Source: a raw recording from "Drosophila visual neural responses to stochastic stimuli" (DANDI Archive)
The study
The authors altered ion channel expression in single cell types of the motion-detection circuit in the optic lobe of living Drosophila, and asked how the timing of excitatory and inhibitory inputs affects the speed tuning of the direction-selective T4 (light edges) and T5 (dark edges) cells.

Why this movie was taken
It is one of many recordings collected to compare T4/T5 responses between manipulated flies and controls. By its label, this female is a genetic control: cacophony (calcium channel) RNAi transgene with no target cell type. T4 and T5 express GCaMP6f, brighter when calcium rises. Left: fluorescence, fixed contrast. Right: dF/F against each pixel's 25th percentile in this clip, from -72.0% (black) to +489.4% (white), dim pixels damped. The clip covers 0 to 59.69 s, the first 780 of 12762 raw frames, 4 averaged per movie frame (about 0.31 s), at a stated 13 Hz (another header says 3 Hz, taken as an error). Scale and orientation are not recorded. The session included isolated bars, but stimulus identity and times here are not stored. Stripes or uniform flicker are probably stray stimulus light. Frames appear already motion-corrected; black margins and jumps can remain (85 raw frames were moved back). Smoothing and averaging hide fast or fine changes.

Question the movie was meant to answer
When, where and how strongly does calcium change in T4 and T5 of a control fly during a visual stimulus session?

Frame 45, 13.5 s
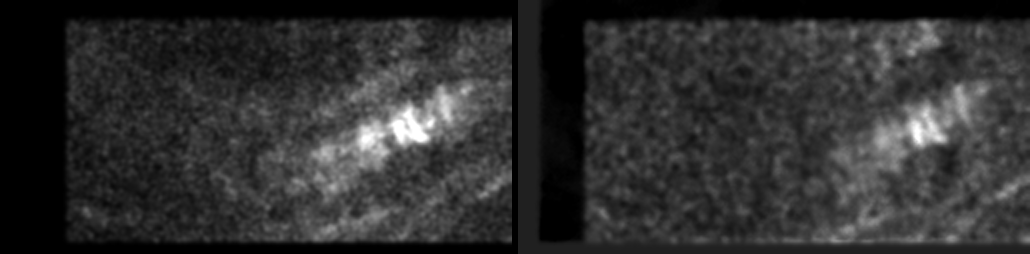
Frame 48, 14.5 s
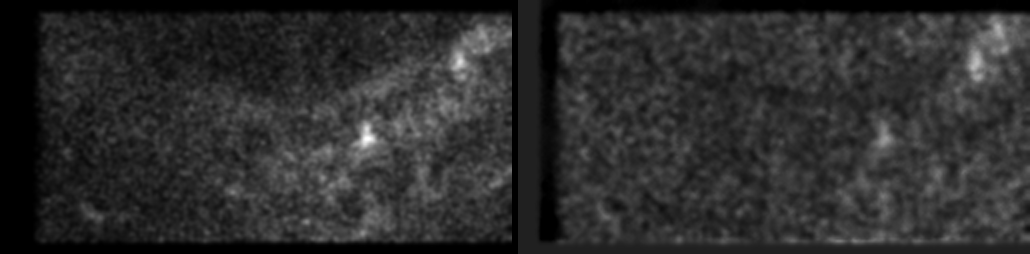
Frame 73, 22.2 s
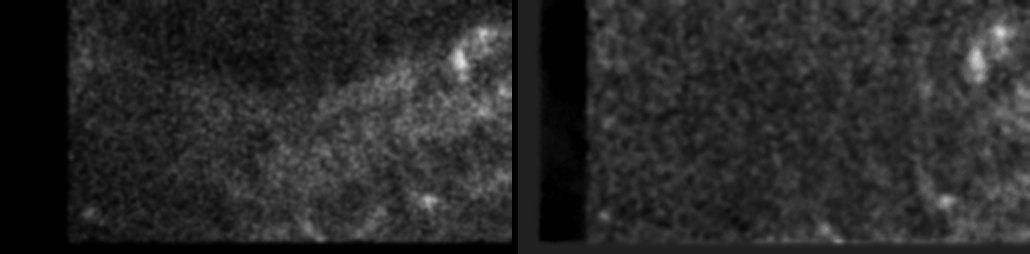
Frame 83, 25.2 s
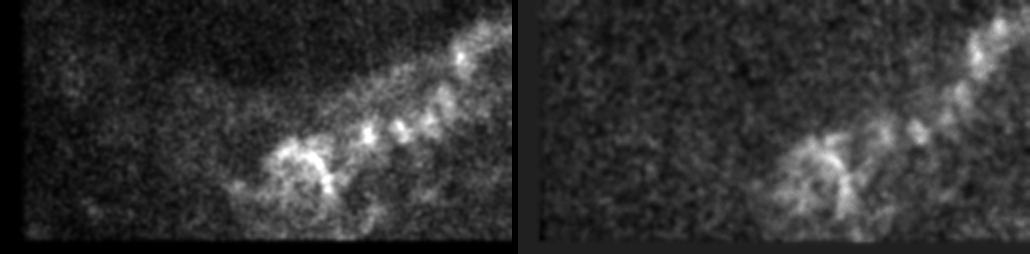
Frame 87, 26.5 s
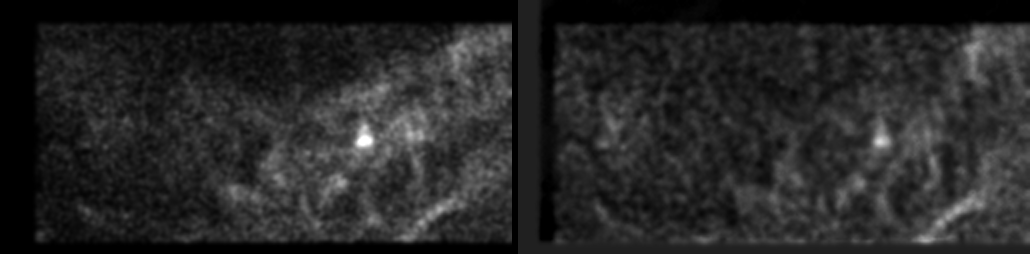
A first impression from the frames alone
Two neighbouring sets of processes hold prolonged responses after different sweeps of a pair, largely regardless of direction. The compact focus stays bright longest after the second sweep in each direction (about 25.2-30 s and 46.5-50.5 s). The streaks to its right stay active longest after the first sweeps (weakly to 16 s, strongly at 34.8-40 s). Sorted this way, the persistence follows sweep order rather than motion direction. If sweep order is edge polarity, these could be T5-rich and T4-rich processes, or cells that also signal a maintained dark or bright background. The notes treat both only as slow clearance or longer input. The focus also responds more briefly at 14.5 s and during dim light at 0.6-5 s, so the split is imperfect.

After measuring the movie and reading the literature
One motion-detector spot lingers after dark edges
In one control fly's motion-detecting brain region, one small spot stayed active longer after both passes of a darkening edge than after both passes of a brightening edge, but the opposite behaviour reported for the neighbouring fibres did not hold up.

T4 and T5 cells signal moving light and dark edges. The first reader proposed two neighbouring sites holding calcium after opposite sweeps of a pair. What fails comes first: the opposite behaviour of the streaks is not established. Relative to peak, none of three streak sites sorts by sweep order; in absolute units one of three does clearly. Their longest response also overlaps an image shift of up to 15 pixels, although it begins earlier.

The focus does hold up. Over four of four sweeps its late signal is 111, 269, 35 and 305 units, with half-decay of 1.8, 2.8, 1.8 and 3.1 s, and its first two peaks are similar. Changing region size, registration or normalisation does not alter the order. This is one site with two sweeps per polarity.

Stray screen light shows what sweep order means: it is high after sweeps 1 and 3 and low after 2 and 4. Most other recordings share the schedule. So the focus lasts longer after dark edges. That the pairs differ in direction is inferred from different bands lighting up.

Across 309 tiles, absolute late signal favours polarity 24 to 6, but normalised to peak the counts are 42 and 46 for two against four groupings, so much of the absolute result may be size, not duration. Of five other flies, none shows the opposed pair. One control of the same genotype has dark-lasting tiles that persist under normalisation and without registration; a knockdown fly's light-lasting tiles do not survive removing registration; one is mixed and two show none.

Could processing create it? Clipping can flatten the focus peaks, and averaging four frames hides fast decay, but both act on light and dark sweeps alike, and unregistered pixels give the same order. Clip choice matters more: the excerpt holds only four sweeps of a session of 12762 raw frames.

The reading I keep is modest: polarity-biased duration at the focus, perhaps local enrichment in T5-like processes with sustained input such as Tm9, whose OFF responses are sustained. The focus also responds to light edges, so cell identity and mechanism are untested. A steady background signal is unlikely, since both sites decay while the screen level holds. The source paper could not be opened, and the record does not mention this.

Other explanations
1. Chance: polarity is one of three ways to pair four sweeps and the focus was picked after viewing. Against: decay differs two- to eightfold at one site and a second control has such sites. About 0.25 for the focus.
2. Brain motion, focus shift or movement state, for the streaks. For: up to 15 px shift at 36.6-40.3 s, correlation 0.64. Against: rise precedes the large shift; in small-shift frames streaks are still 302 (bright) v 213 (dark), a window that includes ordinary decay. About 0.4 for the streak tail.
3. Response size, not duration: explains much of the grid's absolute result (24 v 6 absolute, 42 v 46 normalised); cannot explain the focus.
4. Maintained background signal. Against: streaks fall to 197 at 41-44.5 s in bright (dark 195) and focus to 241 at 53-56.5 s in dark (bright 249). For: streaks near 300 at 17-19 s. About 0.05 as a steady signal.
5. Slow calcium clearance. Against as sole cause: the focus decays at two rates from similar peaks. May add to its general slowness.
6. Stray light: subtracted; the focus lasts in the dark.

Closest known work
PMC8371135 (passages opened): nearest. Tm9 responds to full-field OFF flashes with sustained kinetics and Tm4 transiently; Tm9 and T5 tuning correlate (mean 0.8). Same: a route to long dark responses in T5. Left as new: only that one site in a T4/T5 population responds to both polarities but lasts longer after dark edges.
PMC13211874 (passages opened): Mi1 ON plateau; small full-field flash responses in control T4/T5 terminals, larger in T4 when C2 or C3 is blocked. Differs: flashes, blocked neurons.
PMC8967382 (passages opened): L3 and L1's sustained component signal luminance, higher in the dark. Differs: lamina cells.
PMC6917495 (abstract only): T5 fast depolarisation and persistent offset hyperpolarisation. Differs: electrophysiology.
PMC5582866 (abstract only): T4 ON and T5 OFF selectivity.

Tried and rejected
Paired opposite-sign claim: rejected after peak normalisation, 0 of 3 streak sites. Tissue-wide polarity sorting in this movie: not kept, because normalisation removes it. The light-lasting set in rec_15982637: not robust to leaving out registration (10 v 26), and its registered traces dip below zero at edge times, a registration failure. Whole-period bright-dark maps and circular shift: largest polarity contrast in the main movie (SD 0.147 v 0.082, 0.093) but not significant by circular shift. Steady luminance signal: rejected.

